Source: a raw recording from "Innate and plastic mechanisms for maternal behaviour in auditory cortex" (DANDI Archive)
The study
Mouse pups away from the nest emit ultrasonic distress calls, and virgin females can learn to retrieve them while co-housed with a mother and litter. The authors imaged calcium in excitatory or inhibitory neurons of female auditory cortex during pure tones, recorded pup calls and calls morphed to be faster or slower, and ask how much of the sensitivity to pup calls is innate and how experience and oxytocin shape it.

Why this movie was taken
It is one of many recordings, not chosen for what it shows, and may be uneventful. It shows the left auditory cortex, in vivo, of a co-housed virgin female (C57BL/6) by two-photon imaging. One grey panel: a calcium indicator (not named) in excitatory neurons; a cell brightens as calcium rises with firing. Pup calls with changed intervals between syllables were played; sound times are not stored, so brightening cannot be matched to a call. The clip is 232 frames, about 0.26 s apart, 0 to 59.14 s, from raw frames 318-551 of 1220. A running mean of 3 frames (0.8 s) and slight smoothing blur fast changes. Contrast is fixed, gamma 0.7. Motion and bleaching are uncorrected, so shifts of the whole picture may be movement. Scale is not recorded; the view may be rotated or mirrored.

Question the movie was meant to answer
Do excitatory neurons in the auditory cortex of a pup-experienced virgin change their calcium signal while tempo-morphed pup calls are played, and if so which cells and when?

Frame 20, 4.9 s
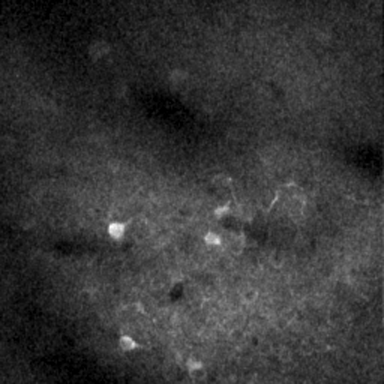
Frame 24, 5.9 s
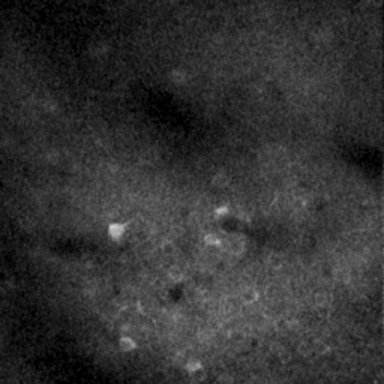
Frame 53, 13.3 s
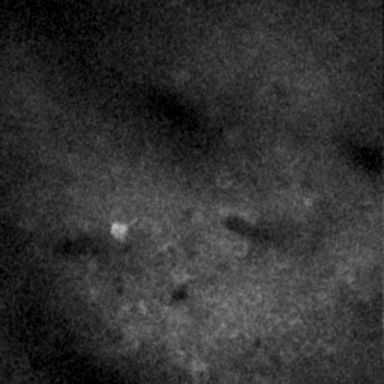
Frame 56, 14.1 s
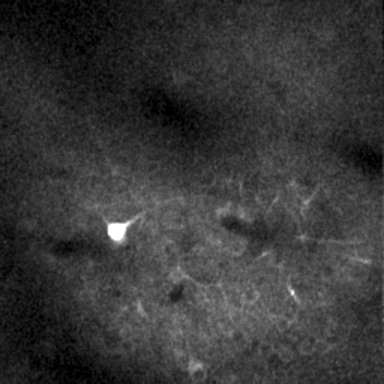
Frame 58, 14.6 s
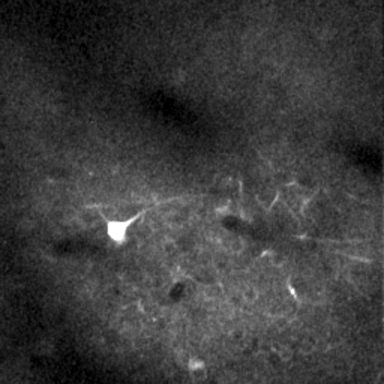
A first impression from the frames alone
An ordered sequence of separate cell groups may repeat about 30 s apart. The soma below the vessel bursts near 5.1 and 34.6 s. The far pair (triangular soma and vessel-end soma) follows at about 8.4 and 38.1-38.4 s. Both order and lag (about 3.3-3.8 s) are similar, and the repeat interval is close to 30 s. The notes describe the two groups separately, not as one sequence. A repeated stimulus block, or a spontaneous sequence of assemblies, could produce this. It rests on two repeats only. Other cells do not follow it: the crescent soma fires at 4.9 s but is dark at 34.9 s, and the weak rises below the vessel near 12 and 25 s have no far-pair follow-up.

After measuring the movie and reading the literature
Repeated cell sequence fails in sister recording
In one minute of mouse hearing-cortex imaging, one cell flashed and two distant cells followed some seconds later, twice, about 30 seconds apart; in a sister recording the same cells did not keep that order or delay (0 of 2 large flashes), so it is most likely coincidence.

Two tests needed for a firm verdict cannot be run: matching to sound times, which are not stored, and following the cells through all 1220 raw frames. What could be tested went mostly against a sequence.

The soma below the small vessel bursts strongly at 5.1 and 34.6 s. Beyond the large vessel, a triangular soma follows at 8.4 and 38.4 s. The reported order, lags (3.3 and 3.8 s) and roughly 30 s interval are right for these two cells. The dim vessel-end soma fits less well: it peaks at 10.0 s on the first pass and is active at other times. Averaging three frames cannot create such lags, but a one-minute excerpt can show only two passes.

The same field was recorded again during morphed calls (image correlation 0.97). There the leader bursts at 13.8 s and the triangular cell strongly only at 21.8 s; at 50.9 s all three fire together. Thus the lag holds for 2 of 2 large leader bursts in the first recording and 0 of 2 in the second, or 2 of 6 and 0 of 4 if weaker bursts count. Across 60 active regions, coupling between cells is reproducible from one recording to the other at zero lag (r 0.27) and weakly at about 1.5 s (0.12), but not at 3.3-3.8 s (0.01).

Shifted traces contain as many matched two-pass pairs as the real ones at two of three event thresholds (27 against 39 in the main test), and that test, run on sparse regions, detects an injected six-cell sequence in 95% of runs. At the strictest threshold real pairs exceed shifted ones at the borderline (3 against 0.8, p 0.053). The chosen pair is also unlikely alone, but it was chosen after looking. A stimulus-ordered repeat therefore stays open, at about 14%; chance is about 80%. Motion just before 38.4 s and field-wide brightening near the events further weaken the second pass.

One ordinary fact remains: this one pair, the triangular and vessel-end somata, is correlated in 2 of 2 call recordings (r 0.74 and 0.87; equal-size regions 0.72 and 0.87, exceeded by 7 and 0 of 1,729 pairs), also after removing field brightness and shift. The tones movie cannot test it, because the cells cannot be matched there.

The nearest paper opened, PMC9534770, already describes co-active assemblies in mouse auditory cortex, and PMC2599887 the problem of repeats no commoner than in shuffled data. The source paper could not be opened; the record mentions no sequences. Nothing new is left.

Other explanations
(1) Each group driven by its own call in a repeating stimulus order: about 14%. For: sounds were playing; another order in rec_15980507 could break the lag; borderline strict-threshold excess; borderline 2.6 s modulation of field brightness in rec_15980507 and the tones movie (6.0 and 6.4 against 95% limits of 6.8 and 7.0). Against: no 30 s population excess, no significant cadence in the main clip, crescent and other cells do not repeat. Cannot be tested without sound times. (2) Spontaneous ordered assemblies: about 3%. Against: 0 of 2 in rec_15980507 and non-reproducible coupling at this lag. (3) Motion or focus shift: about 3%. For: motion just before 38.4 s. Against: no like episode at 8.4 s; far-pair correlation survives regression on shift. Field-wide brightness peaks near 4.9, 7.9, 34.6 and 38.1 s coincide with the events and could contribute to any of these; their periodicity is not significant.

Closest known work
PMC9534770 (opened in passages), nearest: two-photon GCaMP6s in mouse auditory cortex; sound-specific and ongoing assemblies of co-active neurons. Same: co-active cell groups in this area. Differs: sound times known, up to 1,200 cells, 30 Hz; I read no 30 s ordered sequence in the passages opened. Nothing is left as new. PMC2599887 (opened in passages): whether repeated cortical activity sequences exceed shuffled data, discussing Mokeichev 2007, where surrogates held as many repeats. Same: the same statistical pitfall. Differs: intracellular, millisecond scale. PMC8387235 (opened in passages): maternal study with photometry and tetrodes in auditory cortex; no cell sequences in those passages. PMC3689151 (not opened, search abstract only): repeating sequences in hippocampal slices.

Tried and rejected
Population similarity against lag: no 30 s excess; its short-lag excess was followed up by pairwise tests, which showed none. Uniform-placement chance for the chosen pair (0.003): rejected as post hoc. Stimulus clock in field brightness: not significant in any EV17 movie. Tones movie as a control (r below-triangular 0.26-0.13 at the lag, rank 0.125; triangular-vessel-end r 0.02): not used, because cells cannot be matched securely. The first reader's predicted raw frames 568 and 585 lie outside the clip; similar frame numbers in rec_15980507 belong to another recording. Three-frame averaging blurs timing by about 0.8 s but cannot create 3-4 s lags; the 59 s excerpt limits the case to two passes and could hide further ones.

